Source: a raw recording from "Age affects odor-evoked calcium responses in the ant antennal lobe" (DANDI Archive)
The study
The authors use volumetric two-photon calcium imaging in living clonal raider ants (Ooceraea biroi) to ask whether odour coding in the antennal lobe differs between young, nurse-like workers (about two weeks old) and older, forager-like workers (about two months old). Ants received five general odorants or two alarm pheromones at 3% or 48%, or paraffin oil solvent.

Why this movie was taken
It is one recording of many in that comparison, not selected for what it shows. A 60-day-old worker (clonal line B; ie1-DsRed, ObirOrco-QF2, 15xQUAS-GCaMP6s) was given 48% 3-hexanone, a general odorant, triggered from 2.4 to 7.4 s. GCaMP6s reports calcium in Orco-positive olfactory sensory axons in the glomeruli. Right antennal lobe; up is lateral, right is anterior. Top row: mean of 4 planes 25-70 µm deep; bottom: 4 planes 85-130 µm deep. Left: fluorescence; right: dF/F against the first 3 volumes (dark grey no change, brighter a rise, black a fall). 40 volumes, 1.21 s apart, 0 to 47.18 s; 0.385 µm per pixel. Only 8 of 33 planes are used, so some glomeruli are missed. Planes were aligned in x and y only: depth shifts can give flicker or lobe-wide bright and dark mottling, and bleaching slow dimming.

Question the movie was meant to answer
Does calcium in the antennal lobe glomeruli change around the odour, and if so where, when and in which direction?

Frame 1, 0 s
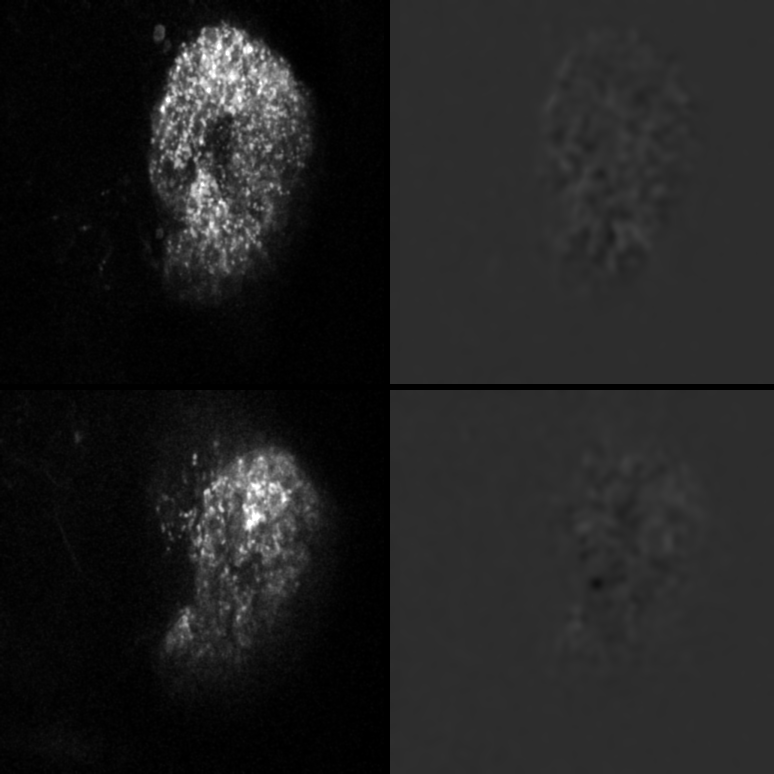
The antennal lobe is at rest, about two seconds before the odour trigger. It is the ant's first olfactory relay: sensory neurons in the antenna send axons here, and those sharing a receptor generally converge on one glomerulus, of which this species has about 500. When an odorant opens a receptor-Orco cation channel, the neuron fires. Spikes reaching its terminals admit calcium, which drives transmitter release onto projection neurons and local interneurons and brightens GCaMP6s.

Only Orco-positive sensory axons carry the sensor, so the densely speckled lobe is their terminal arbors packed into glomeruli. The dark central gap in the shallower planes is probably core neuropil or tracts made of unlabelled neurites. The brighter clusters, including one in the lateral part of the deeper planes, could reflect denser axons, more sensor or higher resting calcium; brightness alone cannot separate these.

Both depths show only fine, weak mottling in dF/F, with no glomerulus-sized rise or fall. This volume belongs to its own baseline, so near-zero change is expected and says nothing about absolute resting activity. The test is whether 48% 3-hexanone recruits a restricted set of glomeruli, and whether any are instead suppressed, in this forager-aged worker.

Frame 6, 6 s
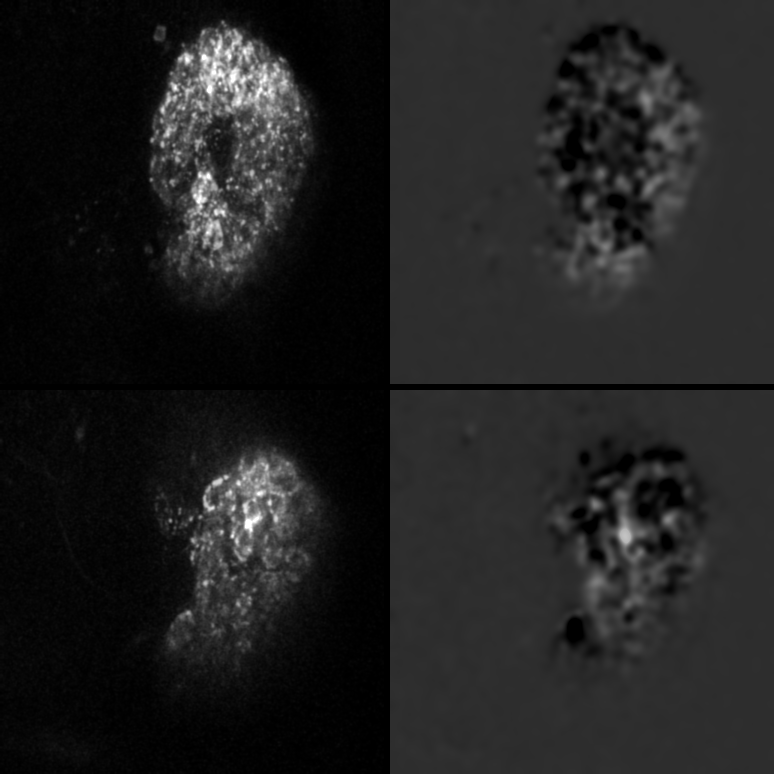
Sensory axon terminals probably begin to respond by 6 s, in the same volume in which the antennal lobe moves in depth. Different tissue comes into the planes: the deeper arbors now show ring-like glomerular outlines where there was speckle, and bright and dark patches appear at both depths at once. Most of that mottling cannot be read as calcium. In this ant's isopropanol recording the lobe shifts at the same moment, with a similar dark posteromedial patch, so that patch is best read as displacement.

The focus beside the deep lateral cluster is different. It rises from under 10% at 5 s to about 40% at 6 s. It also rises by 6 s in a second 3-hexanone recording from this ant, whereas the isopropanol shift raises the matching place by only about 12%. An odour-driven calcium rise on top of the displacement is therefore the better reading. Onset more than 2 s after the trigger fits the time odour needs to reach the antenna.

From 4 to 5 s the shallow axons stay close to baseline, so there is no broad early recruitment. A small focus in the medial half of the deeper planes rises weakly, but it was low and unsteady during the baseline, so it is only a possible early response.

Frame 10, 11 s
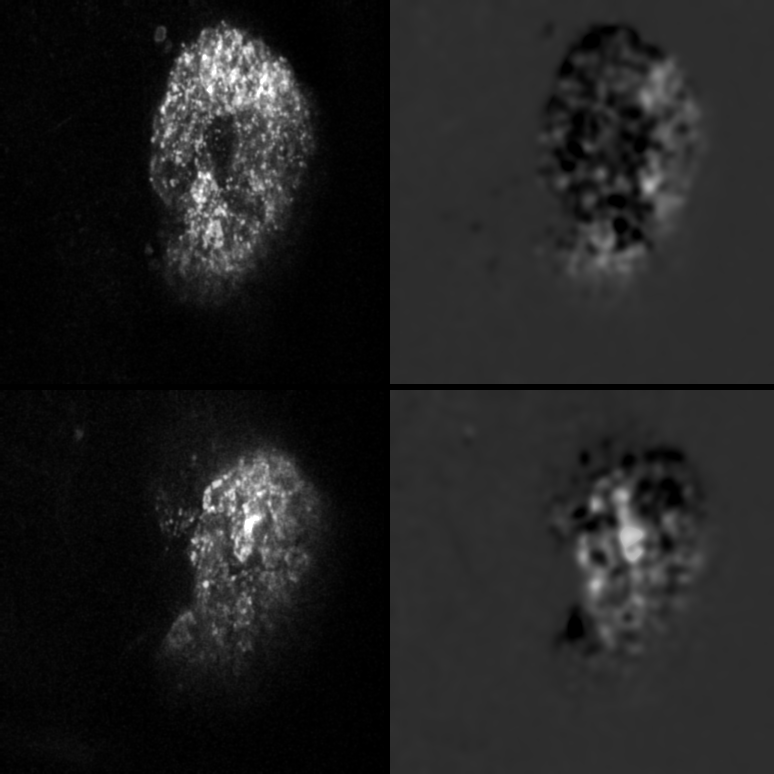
A restricted set of sensory axon terminals is gaining calcium. The lobe has largely settled at its new depth, and most dark dF/F patches hold still from 6 to 11 s. Meanwhile the focus in the lateral cluster of the deeper planes climbs from about 40% to nearly 70%, fastest up to 8 s, and spreads into an elongated patch. Smaller foci strengthen along the posterior edge there. At the more medial of two anterior sites in the shallower planes, terminals rise from about 35% at 6 s to 70% by 10 s, then begin to level off.

The deep focus and the medial anterior site both also brighten in a second 3-hexanone recording from this ant, while isopropanol leaves the matching places within about 10% of baseline. That favours 3-hexanone opening a particular set of receptor-Orco channels. The more lateral anterior site rises too, but hardly at all in the repeat and by up to about 20% with isopropanol, so it is probably displaced tissue.

The signal outlasts the 7.4 s trigger end, perhaps through lingering odour, continued firing or slow GCaMP6s decay. The fixed dark patches look like displacement and are not evidence of suppression.

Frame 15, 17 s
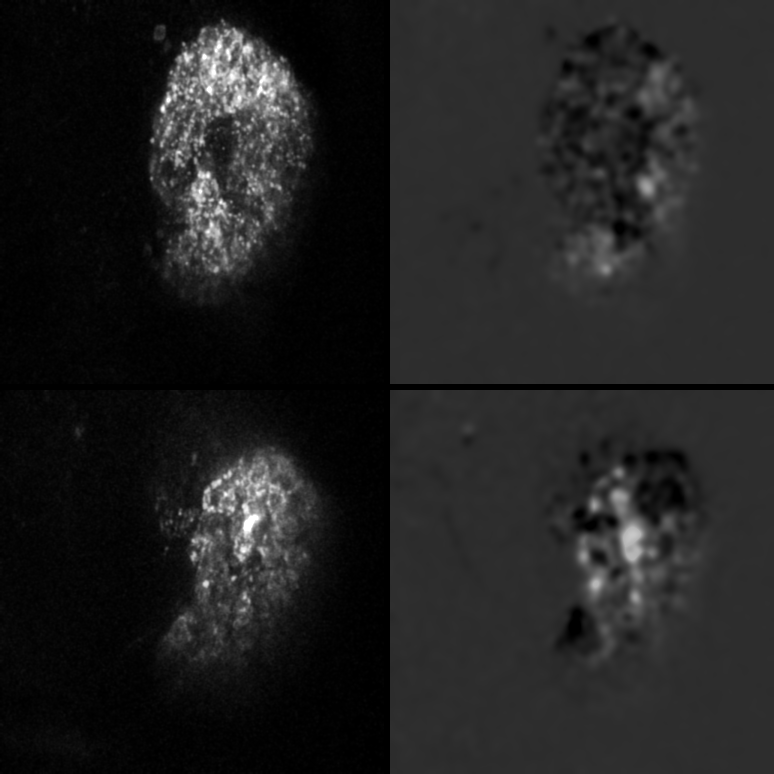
The antennal lobe holds nearly steady until 16 s, then shifts again by 17 s, probably part-way back toward its starting depth. Across the shallower planes most dark patches fade together within one volume. A lobe-wide change that abrupt fits moving tissue better than hundreds of axon types recovering from inhibition, so it strengthens the view that these patches were not suppression.

The axons at the more medial anterior site in the shallower planes remain the brightest there as the mottling around them fades, although they drop from about 65% to 50% with the shift. A local calcium rise is what remains when displacement is partly removed. The more lateral anterior site weakens further, as displaced tissue should.

In the deeper planes the lateral cluster remains bright almost 10 s after the trigger ended, with little decay since 8 s. In a second 3-hexanone recording from this ant the same region is also still raised at this time, and with isopropanol it is not. The plateau is therefore probably mostly calcium. Lingering odour or sustained firing could hold it up, because slow GCaMP6s decay alone should have dimmed it.

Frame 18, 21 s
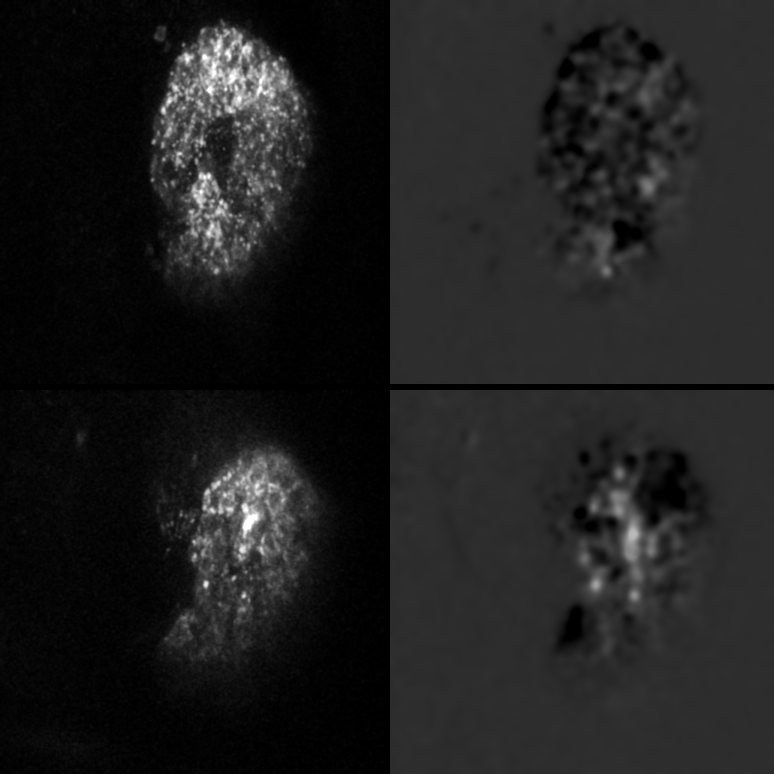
The shallower part of the antennal lobe nearly regains its starting depth at 19 s, then moves away again by 21 s; the deeper part returns only partly. The shallow dark patches almost vanish and then return across the lobe within one volume, far too synchronously for renewed inhibition of so many axon types, so they are again best read as displacement.

The 19 s volume is therefore the most informative so far. With the surrounding tissue near baseline, axon terminals at the more medial anterior site in the shallower planes are still about 40% above rest, some 12 s after the trigger ended. They stand out from their neighbours by the same margin at 21 s, so the new shift barely affects them.

The deeper planes now show a wider raised zone around and anterior to the lateral cluster, covering about a fifth of the sampled lobe. It has the same layout as the response in this ant's other 3-hexanone recording and no counterpart with isopropanol, so 3-hexanone probably recruits a group of deep glomeruli. The focus in the cluster narrows and dims from about two thirds above rest at 17 s to 40% at 21 s, without rebounding when the displacement pattern returns, which favours calcium clearing as firing wanes.

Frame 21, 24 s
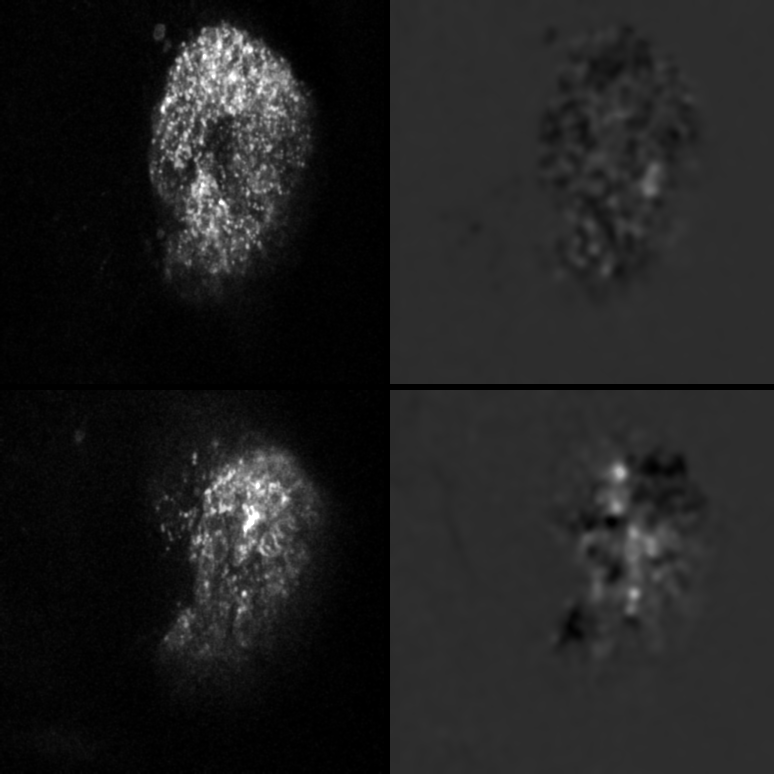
The antennal lobe holds its displaced position through 22 s, then its shallower part swings back near the starting depth by 23 s and largely stays there. The shallow dark patches lift together in one volume, again as moving tissue would make them.

With that mottling reduced, the axon terminals at the more medial anterior site in the shallower planes remain visible at 23 and 24 s. They are now about 30% above rest, less than half their level at 10 s, so calcium has been falling gradually beneath the movements. A rise lasting about 16 s beyond the trigger is too long for GCaMP6s decay alone, which can cover only the first few seconds. Lingering odour or continued firing is likelier, and odour that reached the antenna late probably also left late.

In the deeper planes, the elongated focus in the lateral cluster falls to about 20%, consistent with calcium clearing, though the shift contributes. A more lateral spot brightens in step with the lobe's moves. The matching place rises and falls with lobe shifts under isopropanol too, so this is probably not a late response.

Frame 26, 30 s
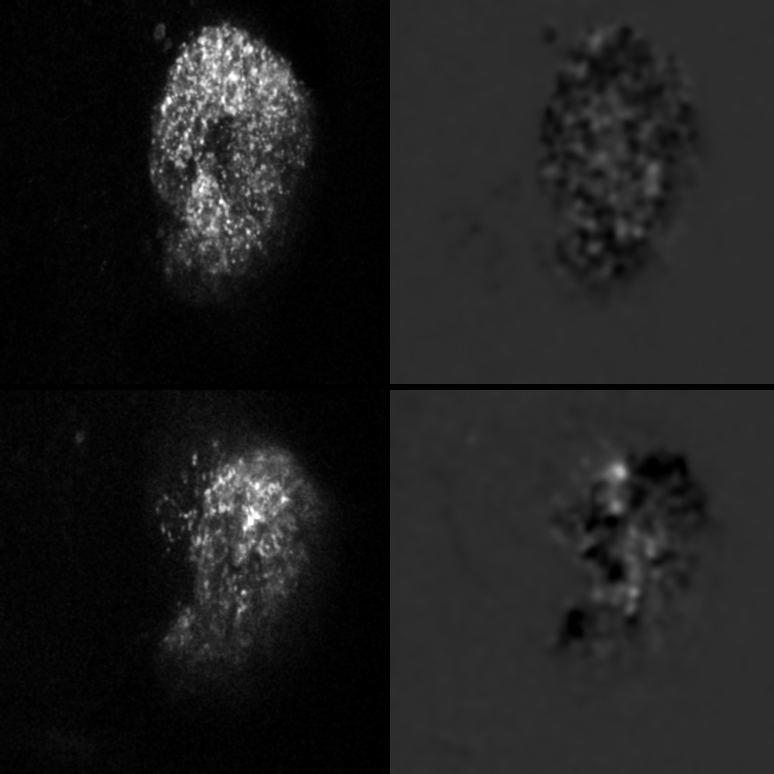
The sensory axon terminals at the more medial anterior site in the shallower planes are probably losing calcium. Their signal fades gradually from about 30% above rest at 24 s to under 20% at 30 s, and no abrupt lobe shift accompanies the fade. Falling input and calcium extrusion are plausible. Slow depth drift could still contribute, because mottling across the lobe strengthens over the same seconds.

In the deeper planes, the central band of raised signal also weakens, while neighbouring dark patches deepen. One patch at the anterolateral edge has darkened steadily, as it also does in this ant's other 3-hexanone recording but much less with isopropanol. A modest calcium fall there is possible, yet drift and bleaching would look similar, so it is weak evidence of inhibition. The most lateral spot stays bright throughout, which supports a lasting displacement offset over a transient late response.

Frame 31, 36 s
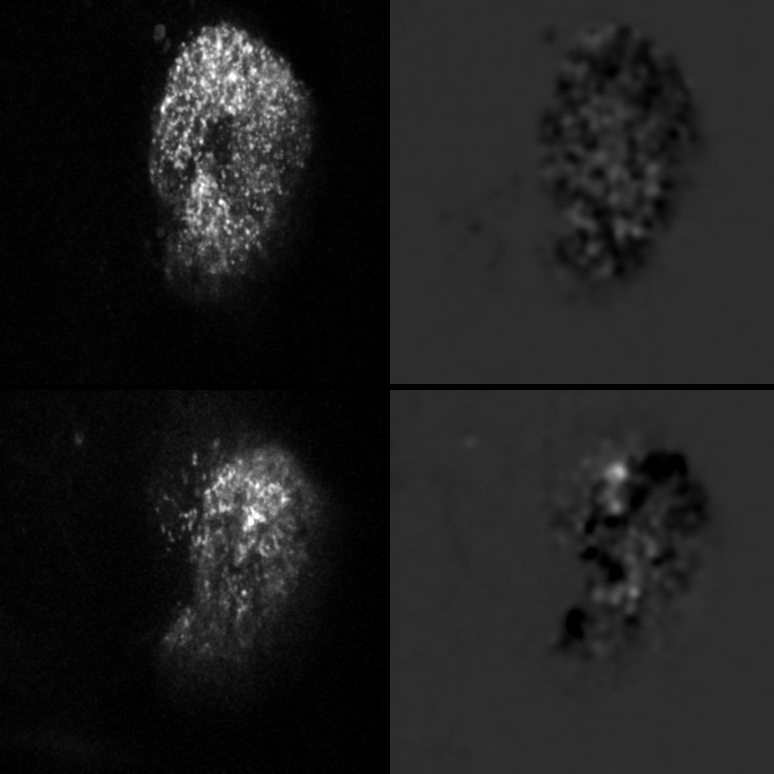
The sensory axons show no new activation from 30 to 36 s, and the antennal lobe makes no abrupt move. At the more medial anterior site in the shallower planes, the terminals sink from under 20% to about 10% above rest, into the surrounding mottling. That fits calcium returning toward rest nearly 30 s after the trigger ended.

In the deeper planes, the central band also weakens slightly while the dark patches beside it and in the posteromedial cluster deepen a little. A slow, shared downward trend is more likely bleaching or gradual depth drift than odour-driven inhibition, although some calcium clearance in the band is possible. The most lateral spot holds almost unchanged, as tissue left at an altered depth would, so its persistence should not be counted as a sustained 3-hexanone response. Its dark anterior neighbour has reached the lowest level the dF/F display can show, so a further fall there would be invisible.

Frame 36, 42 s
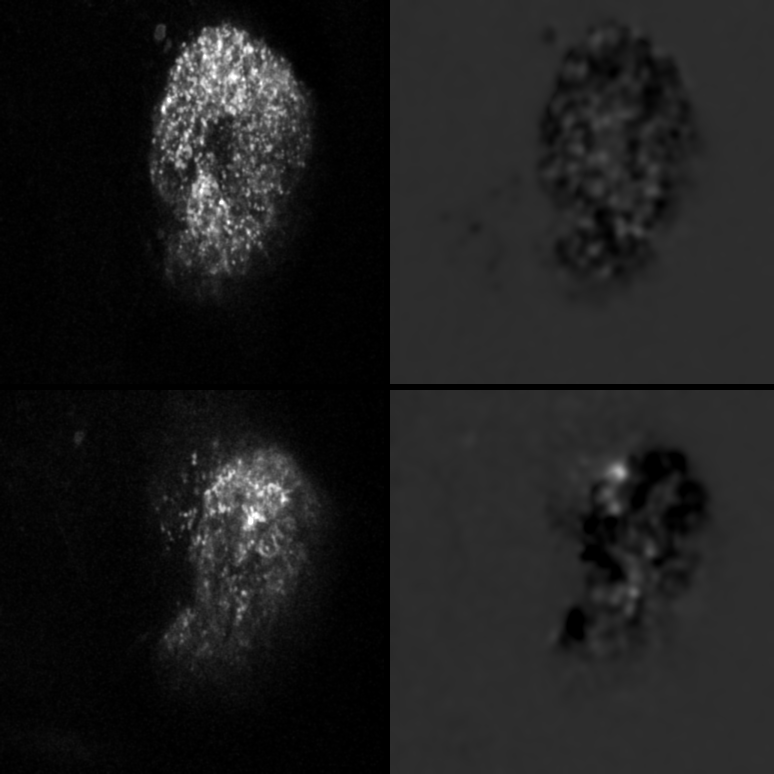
The antennal lobe probably makes another small depth shift between 39 and 40 s, and the sensory axons show no new odour-like activation. In the deeper planes, separate dark patches along the posterior edge merge while the anterior edge also darkens, all within about one volume, and both then hold to 42 s. The shallower mottling rearranges modestly at the same moment. Late inhibition of some axon terminals cannot be ruled out, but onset at opposite edges together, more than 30 s after the trigger ended, fits displaced tissue better. A step this quick also argues against bleaching as the main cause of this darkening.

The terminals at the more medial anterior site in the shallower planes remain lost in the mottling, consistent with calcium having returned close to rest. The most lateral deep spot persists through the step with only its faint surround weakening, so it still looks like a lasting offset and offers no evidence of renewed firing.

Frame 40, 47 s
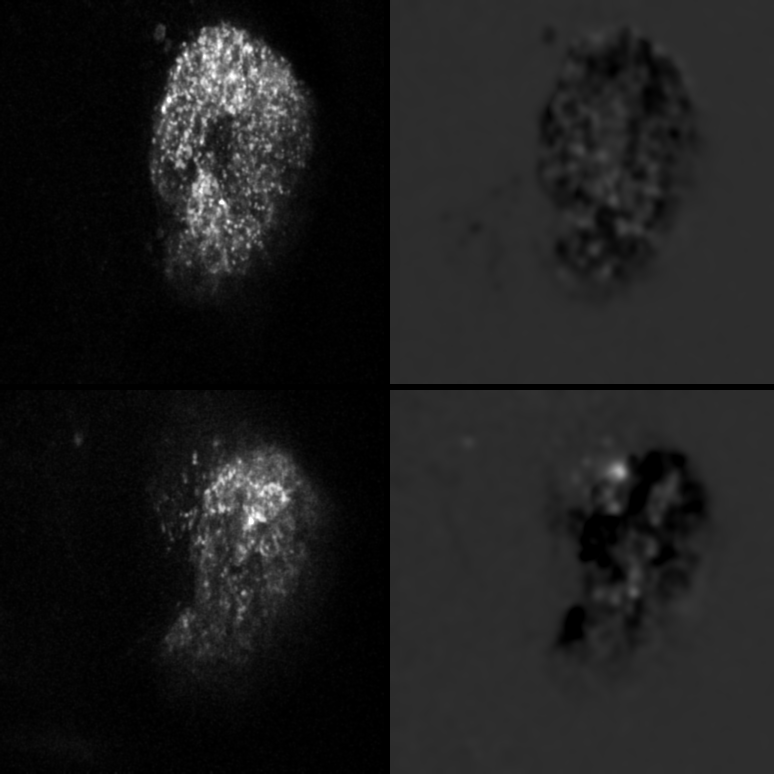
The sensory axons show no new response from 42 to 47 s. The shallower part of the antennal lobe comes close to its starting depth at 44 to 45 s, while the deeper part stays displaced to the end. In that near-matched view, terminals at the more medial anterior site are within a few percent of rest. At a similar depth at 19 s they were about 40% above it, so calcium there has recovered, and the earlier rise was not simply a depth offset.

In the deeper planes, the central band sharpens at 44 s and softens again by 45 s, which is no more than flicker. The most lateral spot and the dark edge and posteromedial patches hold. Nearly 40 s after the trigger ended, such a fixed pattern still fits displaced tissue and bleaching better than sustained firing or inhibition, although modest suppression could be hidden within it.

The medial anterior site and the deep lateral cluster are the best candidates for calcium increases. Both recur in a second 3-hexanone recording from this ant and are absent with isopropanol, so selective excitation by 3-hexanone is likely, with no convincing suppression. A paraffin-oil trial was not compared, so a solvent contribution is not excluded.

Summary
Olfactory sensory neurons carry odour signals from the antenna to the antennal lobe, where axons sharing a receptor generally converge on one glomerulus. Firing admits calcium into their terminals, driving transmitter release and brightening GCaMP6s.

The axons stayed near baseline at first, apart from weak, ambiguous changes in the deeper planes at 4 to 5 s. By 6 s, during the odour trigger, the lobe had moved in depth, producing bright and dark patches at both levels, and a focus in the deep lateral cluster had begun to rise. It climbed to about 70% above rest and held until 16 s, while terminals at one medial anterior site in the shallower planes peaked near 70% around 10 s. The lobe then moved repeatedly between 17 and 23 s. When its shallower part came near its starting depth, at 19 s and 23 to 24 s, the medial anterior terminals still stood out, at about 40% and then 30%. They faded to about 10% by 36 s and to near rest at 44 to 45 s, when the shallow planes again nearly matched the start. The deep focus dimmed from 17 s. Another small shift probably followed at 39 to 40 s, with no new response by 47 s.

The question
The movie answers yes for rises, with caution. Calcium probably increases in axon terminals of a restricted group of glomeruli: a deep set in and around the lateral cluster, covering about a fifth of the sampled deep lobe from 11 to 19 s, and one or a few glomeruli at the shallow medial anterior site. Both sites also brighten in a second 3-hexanone recording from this ant, more strongly in the deep planes. In this ant's isopropanol recording the lobe moves similarly at 5 to 6 s but neither site responds, so displacement alone is unlikely to explain them. Onset is at about 6 s, where it coincides with the movement; the repeat and two other ants also show clear rises by 6 s. No fall is convincing: the shallow dark patches come and go with lobe shifts, and the posteromedial dark patch also appears with isopropanol. A slow anterolateral darkening in the deep planes recurs in the 3-hexanone repeat and could be weak suppression, but drift and bleaching remain possible. Planes were missed and no paraffin-oil trial was compared, so a solvent contribution is not excluded.

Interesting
1. The response was late and long. It began more than 2 s after the trigger and stayed visible at the medial anterior site about 16 s after the trigger ended. In the same-ant repeat the signal was also prolonged. Odour arriving late and lingering at the antenna, or prolonged receptor firing, explains this better than sensor decay. In flies, the pattern across olfactory receptor axons changes after odour offset (PMC5960692); here the same deep focus simply persisted to 16 s, which leans toward lingering odour. Confidence is moderate for the long duration and low for its cause. Measuring odour at the antenna together with antennal recordings would separate these.

2. The first large lobe movement came during the odour trigger, and this ant's isopropanol recording shows a similar movement at nearly the same time. Coincidence is therefore less likely, and a reaction to stimulus delivery, such as an antennal or head movement or an effect of air flow, more likely. Two recordings cannot show whether odour is needed. Filming the antennae while imaging odour, solvent and air-only trials, with DsRed tracking displacement if it labels suitable tissue, would test this.

3. Ring-like outlines appear in the deeper planes at 11 and 24 s. Sensory axons may concentrate in glomerular rims, leaving cores to other neurites, as reported in honeybees. Confidence is moderate for the outlines and low for their meaning, since glia or uneven sensor could contribute. High-resolution imaging of labelled axons with synaptic and projection-neuron markers would show which.

